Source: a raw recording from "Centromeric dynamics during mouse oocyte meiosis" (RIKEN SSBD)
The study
Confocal time-lapses of mouse oocytes in meiosis, about SUMO, PIAS ligases, Sgo2 and PP2A at centromeres, and about centromeric cohesion.

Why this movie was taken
It is one of several recordings of oocytes expressing dominant-negative PIAS tethered to kinetochores through a Rec8 fragment joined to CENP-C. In some oocytes the fragment is, by its name, cleavable (Rec8f); in others, including this one, it is non-cleavable (Rec8f(nc)). The collection allows the two to be compared. Nobody chose this recording for what it shows, so it may be uneventful. Left panel: fluorescence, a maximum projection of 10 planes 2.6 µm apart; green is mNeonGreen on the fusion, magenta is H2B-mCherry (chromosomes). Right panel: transmitted light, middle plane only. The field is 30 µm, 0.119 µm per pixel. There are 147 frames about 6.02 min apart, from 0 to 879 min; the meiotic stage at the first frame is not recorded. Four frames are missing and black. Jumps of the whole field are probably re-centring by the microscope. Images are smoothed, gamma 0.8, with one fixed contrast per channel, so a weak channel can show mostly background. Bleaching is uncorrected, and depth is lost in the projection.

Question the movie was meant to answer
Where is the tethered fusion over time, and how do the chromosomes behave in an oocyte carrying its non-cleavable form?

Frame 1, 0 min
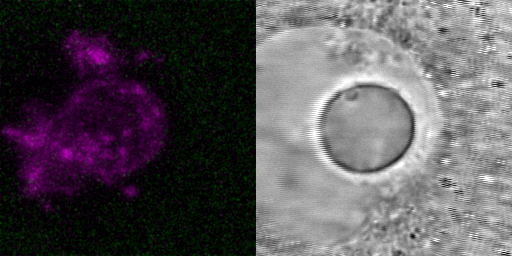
This is a mouse oocyte still in prophase I arrest, with its large nucleus, the germinal vesicle, intact. In transmitted light the smooth nucleoplasm is bounded from the granular cytoplasm and holds one big, dense nucleolus about 11 µm across. H2B-mCherry shows chromatin that is not yet condensed into separate bivalents: it forms an uneven shell around the nucleolus, with brighter clumps and strands reaching into the nucleoplasm. Chromatin around the nucleolus is typical of fully grown oocytes nearing competence to resume meiosis, though this rim is patchy.

When Cdk1 activates, the envelope should break down, the nucleolus disperse, and bivalents condense and align on a spindle. In normal anaphase I, separase cleaves Rec8 cohesin along the arms, while Sgo2–PP2A protects Rec8 at centromeres, keeping sister chromatids paired until meiosis II. PIAS ligases attach SUMO to target proteins. Here dominant-negative PIAS is directed to kinetochores by CENP-C, and its non-cleavable Rec8 linker should resist separase, so the block could persist past anaphase I.

The mNeonGreen fusion gives no centromeric spots above background now. It may be scarce, diffuse or not yet made, so this frame cannot show whether it is tethered.

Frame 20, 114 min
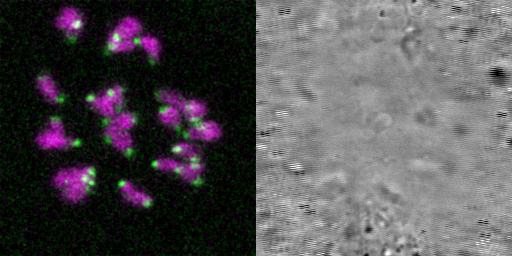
The oocyte has resumed meiosis and is now in prometaphase I. At 18 min the nucleolus had shrunk and lost contrast inside a still sharply bounded germinal vesicle; by 24 min the nuclear boundary was gone and only a nucleolar remnant persisted, so the envelope broke down between those times. This is the expected result of Cdk1 activation. H2B-marked chromatin left the nucleolar surface and compacted into a few clumps, which resolved into bivalents by 60–78 min and have since spread apart. Growing spindle microtubules probably drive this spreading, although the spindle is unlabelled; the bivalents have not formed a plate.

The fusion appeared as faint spots at 24 min, was clear by 30 min and brightened until about 70 min. The spots lie mostly at chromosome ends, where mouse telocentric centromeres are, so the CENP-C part is evidently tethering it. It was probably excluded from the nucleus until breakdown, since in sister oocytes spots appear within about 12 min of breakdown whenever that happens, from about half an hour to one and a half hours into recording. Some bivalents carry spots at opposite ends, as expected if homologous kinetochores are being pulled apart while arm cohesion and chiasmata hold. Homologs remain joined, so the non-cleavable linker is not yet tested.

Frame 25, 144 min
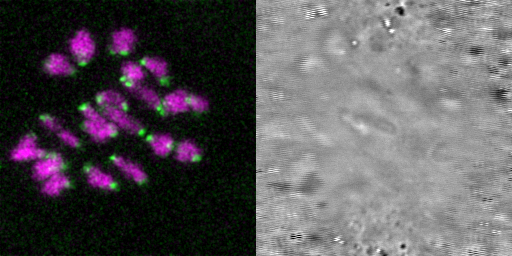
The spindle is probably becoming bipolar, and the bivalents are turning to line up with its axis. At 114 min they pointed in many directions. From 126 min more of the central ones lie nearly parallel, and by 144 min several are drawn out along one shared direction with fusion spots at opposite ends. One has thinned and narrowed at its middle, as expected if homologous kinetochores are pulled apart while a chiasma holds. With microtubules unlabelled, bundles could also be orienting bivalents before stable end-on attachment, which comes late in mouse oocytes.

Congression is incomplete. Outlying bivalents still have their spots facing inward and their arms outward, the arrangement known from the prometaphase belt, where chromosomes surround the young spindle. One peripheral cluster resolved into separate bodies between 138 and 144 min.

The fusion stays at chromosome ends without clear loss. No homologs have visibly separated, so tethered dominant-negative PIAS has evidently not prevented this early orientation.

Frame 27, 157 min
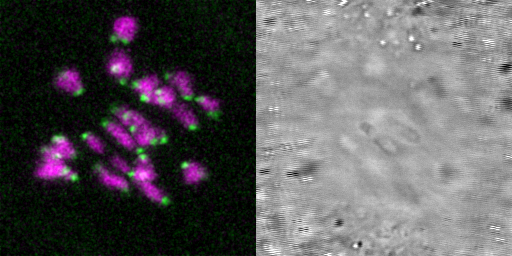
The oocyte is still in prometaphase I. More of its central bivalents now share one axis, consistent with opposing pulls on homologous kinetochores along a maturing bipolar spindle. By 157 min several lie side by side with fusion spots toward opposite ends, but they remain staggered rather than gathered into a plate.

One slender bivalent, the one thinned at its middle earlier, was continuous and shorter at 151 min. By 157 min its spots are about 7 µm apart, with an H2B gap between two half-sized bodies. Probably its homologs are pulled hard while a chromatin link too thin to detect still joins them; early separation or tilting through the projected planes is also possible, and later frames must decide.

Alignment is uneven: peripheral bivalents still have inward-facing spots, and the bodies of one outlying cluster overlap again. The fusion persists at chromosome ends. Nothing indicates a general anaphase, so the non-cleavable linker remains untested.

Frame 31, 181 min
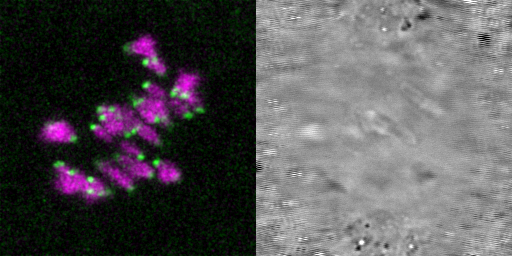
The oocyte remains in prometaphase I, and its spindle is probably capturing outlying bivalents while congression continues. One peripheral bivalent, whose fusion spot had faced inward, shows spots at both ends at 169 min and appears to have joined the central group by 175 min, as expected when its second kinetochore gains an opposing attachment. The bivalents now form a narrower, ragged band across their shared axis, though several outliers still carry inward-facing spots and there is no tight plate.

The slender bivalent helps settle the earlier question. Its H2B gap persists at 169 min, closes at 175 min as its spots come from about 7 to 5 µm apart, and reopens by 181 min at about 6.5 µm. This stretching and recoil favours homologs still joined by a faint chromatin link under fluctuating tension, rather than early separation, although tilting may contribute.

The fusion stays at chromosome ends. Without anaphase, the non-cleavable linker is still untested.

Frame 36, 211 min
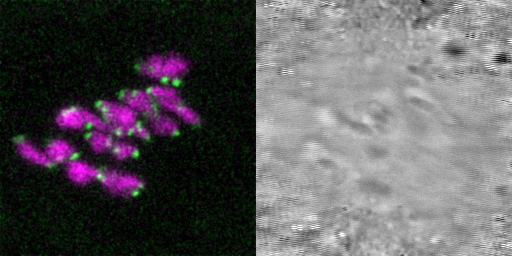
The oocyte is still in prometaphase I. It has brought more outlying bivalents into the shared orientation, but it has not kept them in a plate. From 193 min, one slender bivalent at the edge stands clear of its cluster with fusion spots at both ends, and by 199 min it lies nearly parallel to the central ones, probably because its homologous kinetochores are now pulled toward opposite poles. A rounded neighbour, its visible spot facing inward until 199 min, reaches the main group by 205 min.

Bivalents stood most nearly side by side at 199 min. By 211 min those at one end of the band lie staggered, almost end to end, and spots at the other end still face inward. Alignment is therefore probably being revised through unstable attachments and chromosome oscillation, although spindle tilt could change the projected pattern. Crowding makes the earlier stretched bivalent impossible to follow with confidence.

The fusion remains at chromosome ends, and homologs have not segregated, so the non-cleavable linker is still untested.

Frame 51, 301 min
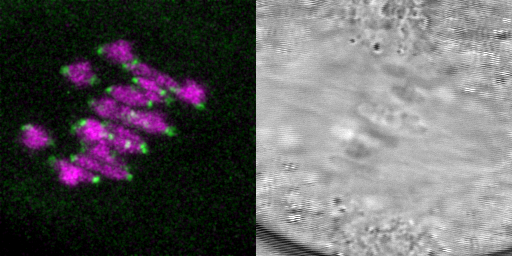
The oocyte, about 4.5 h after envelope breakdown, is in late prometaphase I: most bivalents are now bi-oriented, but congression is incomplete and reversible. At 217–223 min three compact bodies stood apart on one side of the band; they were drawn back as bivalents bunched and overlapped around 241–253 min, and the group then spread from 271 min into a largely parallel set. By 301 min few spots still face inward. Transmitted light shows faint streaks along the shared axis in a granule-poor zone, consistent with a bipolar spindle.

Two compact bodies again stand apart on that side from 283 min, and a third lies at the opposite edge of the band. Each has fusion spots at or near both ends, so they may be bivalents under weaker or unbalanced pull, though overlap leaves univalents possible.

The cortex appears roughly 8 µm from the nearest chromosomes, perhaps from spindle drift or oocyte movement. Weak mNeonGreen-channel signal is higher inside the oocyte than beyond its edge, suggesting an untethered pool or autofluorescence. Centromeric fusion persists; without anaphase, the linker remains untested.

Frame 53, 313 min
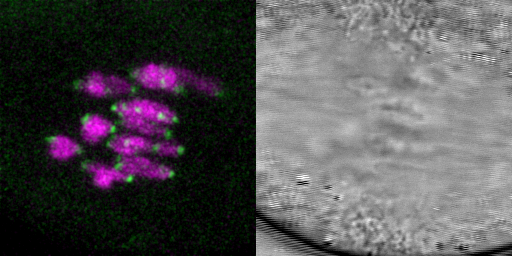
The oocyte remains in late prometaphase I, and its spindle is probably turning and rolling as a unit rather than entering a new phase. The bivalents swing together by roughly 10–15° while staying largely parallel, and the faint spindle-zone streaks reorient with them. Their overlaps and brightness also change, mostly between 307 and 313 min, which suggests that bivalents at different depths are now superimposed. Spindle or whole-oocyte rotation would explain this better than independent movement of each bivalent, so the smaller number of separate bodies is not evidence of fusion or loss.

Congression is still incomplete. Two compact bodies lie on one side of the central group, their fusion spots only about 4 µm apart, against about 7 µm on a stretched central bivalent. They may be bi-oriented under weaker tension, though tilt could also shorten them. The body at the opposite edge is no longer distinct; overlap prevents calling this congression.

The fusion stays at chromosome ends, with no anaphase to test its linker.

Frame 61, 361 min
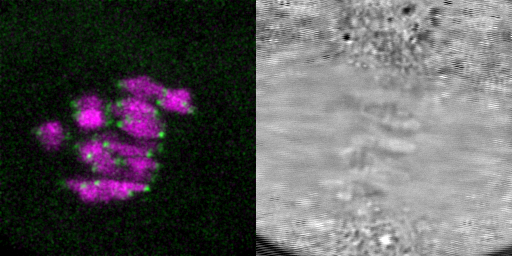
The oocyte, about 5.5 h after envelope breakdown, is still in late prometaphase I, with a bipolar spindle that does not gather every bivalent at its equator. Transmitted light shows a clear, granule-poor zone with faint axial streaks and bivalents stacked across its middle. Most bivalents stay parallel to this axis, but overlaps reshuffle and the band becomes skewed by 355–361 min, suggesting continued spindle rolling plus bivalent oscillation.

Two or three compact bodies remain displaced toward one pole, the farthest roughly 9 µm from the band's middle at 361 min, and another compact body juts from the band's opposite edge. The third of the first group emerges beside an overlapping, stretched bivalent at 319 min, so the earlier count of two was probably low. They often show fusion spots at opposite ends and stay rounded as overlaps change, making tilt less likely as the sole cause. They are probably weakly stretched bivalents with unbalanced attachments, though univalents remain possible.

The fusion persists at centromeres, and anaphase I has not begun; normally it would be expected later, so this is not yet evidence of a block.

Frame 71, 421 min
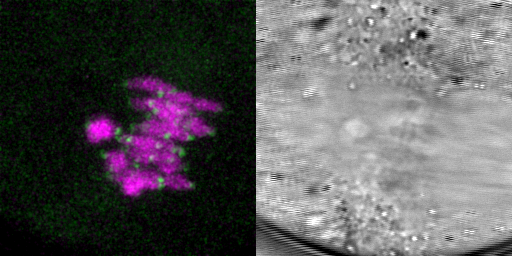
The oocyte, about 6.5 h after envelope breakdown, is still in late prometaphase I, and its spindle keeps correcting chromosome position without achieving a stable plate. The body farthest poleward at 361 min lies against its neighbours by 373–379 min, but two compact bodies stand apart again at 391–409 min. By 421 min one remains displaced, while the other has probably moved about 3 µm into the band's edge, though overlap makes identity uncertain. Such reversible excursions suggest changing or unbalanced attachments. The remaining body's clearest adjacent spot faces the band, leaving its bi-orientation uncertain.

The elongated bivalents rock together rather than turning one way: they tilt by roughly 15° to 379 min, return by 391 min, tilt again to 415 min and are back by 421 min. The whole spindle or oocyte therefore probably swings to and fro. Staggered bivalents and superimposed depths explain the skewed band better than segregation.

Centromeric fusion spots persist but have faded steadily through prometaphase, to about half their peak contrast, while H2B has not dimmed. Depth alone is therefore unlikely; bleaching or turnover of the fusion remains possible, and a similar fall in sister oocytes, with either linker, argues against separase. Anaphase has not begun, so the linker remains untested.

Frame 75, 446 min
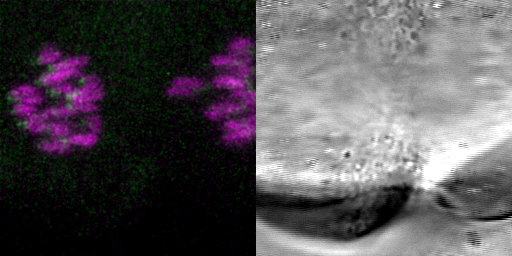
The oocyte has entered anaphase I, about 7 h after envelope breakdown: separase has evidently cut arm cohesin, and homologs are segregating. At 440 min bivalents still formed one crowded group, with gaps beside two small bodies at one edge that could be stretching or first separation. By 446 min two chromosome sets lie roughly 20 µm apart, one cut off by the field, so most of the separation took under about 6 min.

The displaced body carried spots at both ends at 433–440 min, making it probably a bi-oriented bivalent and weakening the univalent reading. One chromosome now trails the far set at about its former level, probably its homolog with farther to travel. Incomplete congression did not prevent anaphase.

Tethered dominant-negative PIAS did not block homolog separation. Dim fusion spots persist on the complete set, displaced toward its pole; the cropped set shows none clearly, though depth or motion may contribute. Persistence is compatible with an uncleaved linker but not specific to it, because sister oocytes carrying the cleavable form also keep centromeric spots through anaphase I. The cortex has deformed beside the midzone, possibly an early furrow.

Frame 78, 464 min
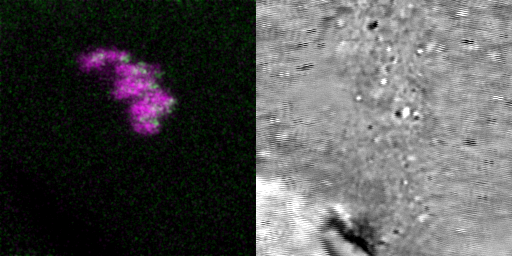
The oocyte is finishing anaphase I and has begun to divide its cytoplasm. The chromosome sets moved further apart, their inner edges going from about 12 µm to at least 18 µm at 452 min and about 24 µm at 458 min, probably through elongation of the unlabelled spindle. Alongside the midzone, the cortical indentation sharpened into a notch and, by 458 min, a cleft between two rounded lobes. This supports a furrow, though the field does not show whether it has closed or how large a polar body will be.

The set in view at 464 min, after a field jump, is probably the one cropped earlier. It has compacted into a curved plate about 12 µm long. A tail at one end may include the trailing chromosome, now joining the others, and no laggard appeared in the visible midzone.

Fusion spots line this set's presumed poleward face and have regained contrast, so their earlier dimness probably reflected cropping, depth or motion rather than loss. Sister oocytes with the cleavable fragment show the same dip and recovery, so persistence here does not by itself show that the linker resisted separase. The crowded plate does not show whether sister chromatids remain paired.

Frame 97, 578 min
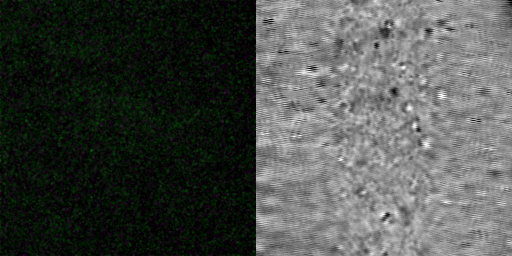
The oocyte's chromosomes leave the imaged volume at the start of this interval, so it does not show how the cell completes meiosis I or whether it enters meiosis II. At 470 min one compact set was still partly in view, with fusion spots concentrated on its presumed poleward face as before; the cleft was already gone and a smooth stretch of cortex showed instead. By 476 min both H2B-mCherry and centromeric spots had gone, and neither is seen again through 578 min. The set had been moving toward the edge of the field since 464 min, so the recorded volume has probably shifted to another part of the oocyte, through failed re-centring or oocyte movement, rather than the chromatin decondensing or the fusion being lost.

What remains is granular cytoplasm whose granules rearrange between frames without a clear common direction, so the cell has not obviously lysed. The faint, unstructured mNeonGreen-channel signal could be an untethered pool or autofluorescence.

Normally the retained set would go directly onto a meiosis II spindle without forming a nucleus. Here, polar body completion, sister chromatid pairing and later retention of the non-cleavable fusion all remain unknown.

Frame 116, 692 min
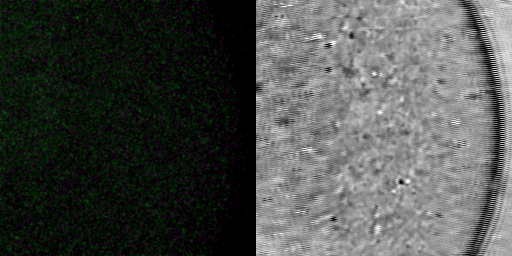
The oocyte is still intact, with its chromosomes outside the imaged volume, so its progress toward meiosis II remains hidden. From 620 min a smooth stretch of its surface comes into view and shifts inward by roughly 2 µm by 692 min, with granular cytoplasm right behind it. This is probably drift or rolling of the oocyte relative to the recorded volume; shrinkage cannot be excluded from one edge. The arc's curvature fits a radius of about 32 µm, far larger than a normal polar body and so probably the retained cell, though the size of the other division product was never seen. Cytoplasmic granules keep changing position, and the visible cortex shows no cleft, bleb or rupture, though the division site is probably elsewhere.

The weak mNeonGreen-channel signal falls away near this edge, so at least part of it comes from the oocyte. Free fusion and autofluorescence remain indistinguishable. With no H2B or centromeric spots in view, neither the persistence of the non-cleavable fusion nor sister chromatid pairing can be judged.

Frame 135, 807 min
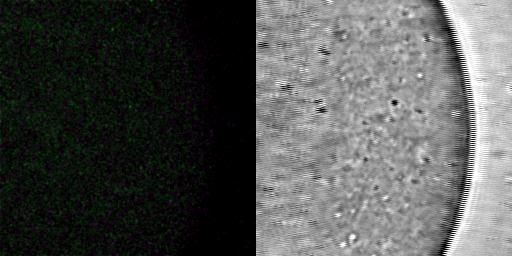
The oocyte remains intact, with its chromosomes still outside the imaged volume, so this interval adds nothing direct about meiosis II. Its visible surface ends about 3–4 µm further inward, but not steadily: it retreats until 747 min, moves partly back by 771 min, and is inward again at 789 min. The arc also tilts and its edge contrast changes, while its radius stays near 33 µm. Reversible movement with unchanged curvature favours drift or rolling of the whole cell over the shrinkage left open earlier.

Granules inside keep rearranging and the surface stays smooth, without blebs or fragmentation, so there is no sign of lysis in this part of the cell. The weak mNeonGreen-channel signal retreats with the edge, again placing its source in the oocyte, though free fusion and autofluorescence cannot be told apart.

About 13 h after envelope breakdown, a normal mouse oocyte would usually be arrested in metaphase II. Whether this one is, and whether its non-cleavable fusion remains at centromeres, cannot be seen.

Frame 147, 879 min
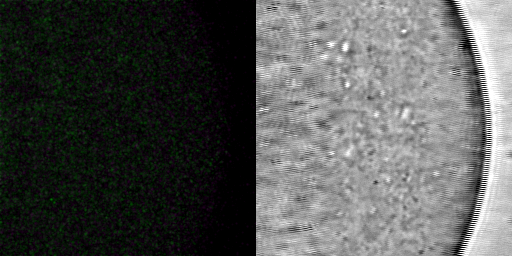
The oocyte is intact when recording ends, about 14 h after envelope breakdown, but its chromosomes are still outside the imaged volume. Its smooth surface stays almost in place until 867 min, then lies 1–2 µm further outward by 879 min without an obvious change in curvature. This reversal of the earlier inward movement further weakens progressive shrinkage and favours small shifts of the whole cell. Cytoplasmic granules keep changing position, and the visible cortex does not bleb or rupture. The weak mNeonGreen-channel signal follows the surface outward, but its source remains unresolved.

Across the movie, the fusion appeared at centromeres at envelope breakdown and was still there after homologs separated. Dominant-negative PIAS therefore did not prevent anaphase I in this oocyte. Persistence of the fusion is compatible with an uncleaved linker but does not demonstrate it, because sister oocytes with the cleavable form also keep centromeric spots on their separated sets. Polar body completion, sister pairing and meiosis II behaviour remain unknown.

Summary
This oocyte began in prophase I, with an intact germinal vesicle and H2B-marked chromatin partly surrounding its nucleolus. The envelope broke down between 18 and 24 min, bivalents were distinct by 60–78 min, and their homologous kinetochores were increasingly pulled toward opposite poles from 126 min. Chiasmata and arm cohesin normally resist this pull, creating tension. Most bivalents were bi-oriented by 301 min, but alignment kept being revised: compact bodies stood apart at 217–223 min, rejoined, were displaced again from 283 min, and one was still displaced at 421 min. Homologs separated between 440 and 446 min, about 7 h after breakdown, so separase had evidently become active. The sets' inner edges were about 24 µm apart by 458 min, with a cortical cleft beside the midzone. One compact set was seen at 464–470 min. From 476 min the chromosomes lay outside the imaged volume; the visible cytoplasm and, later, cortex stayed intact to 879 min, but completion of meiosis I and any meiosis II were not seen.

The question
The movie answers partly. The fusion showed no centromeric spots at 0 min, marked chromosome ends faintly from 24 min and clearly from 30 min, faded to about half its peak contrast by 421 min, and remained on both separated sets, mainly poleward (446–470 min). The fading occurred with either linker in sister oocytes, so it probably reflects bleaching or turnover rather than cleavage. Chromosomes bi-oriented, congressed incompletely and separated as homologs, so tethered dominant-negative PIAS did not prevent anaphase I here. Four sister oocytes with either fusion entered anaphase I roughly 5–7.5 h after breakdown, so this one is not unusual among them, but none lacks dominant-negative PIAS, so delay or subtler defects cannot be judged. By its name the fusion carries mNeonGreen on the PIAS side of the Rec8 fragment, so cutting should release the label from CENP-C. Yet two oocytes with the cleavable form also kept spots on their separated sets. Persistence through anaphase I therefore does not reveal whether the linker resisted separase; the cleavable fragment may be protected at centromeres then, as Rec8 normally is by shugoshin–PP2A (PMC8013787). Sister pairing, meiosis II and later retention are unanswered.

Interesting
1. Anaphase began with a bivalent still displaced at 433–440 min, and one chromosome trailed at 446 min. The spindle checkpoint may tolerate poor alignment, since mouse oocytes respond weakly to a few misaligned bivalents (PMC3898714), or dominant-negative PIAS may weaken it. The displacement is fairly certain, its cause is not. Test: image Mad2 and securin with and without the fusion, then count chromosomes.

2. A slender bivalent pinched at its middle at 138–144 min, opened an H2B gap at 157 min, closed it at 175 min and reopened it by 181 min, its spots moving between about 7 and 5 µm apart. This suggests homologs on a thin, elastic chromatin link, perhaps one distal chiasma. Moderate confidence, since tilt and crowding contribute. Test: finer z-sampling, DNA dye and MLH1 crossover mapping.

3. Centromeric spots first appeared at envelope breakdown, and in five sister oocytes they did so within about 12 min of breakdown, although that came at different times after recording began. This favours nuclear exclusion, or binding switched on at breakdown, over late synthesis; exclusion would spare prophase SUMO conjugation. The timing is firm, the mechanism probable only. Test: add a nuclear-import signal, or hold oocytes in prophase for longer expression.

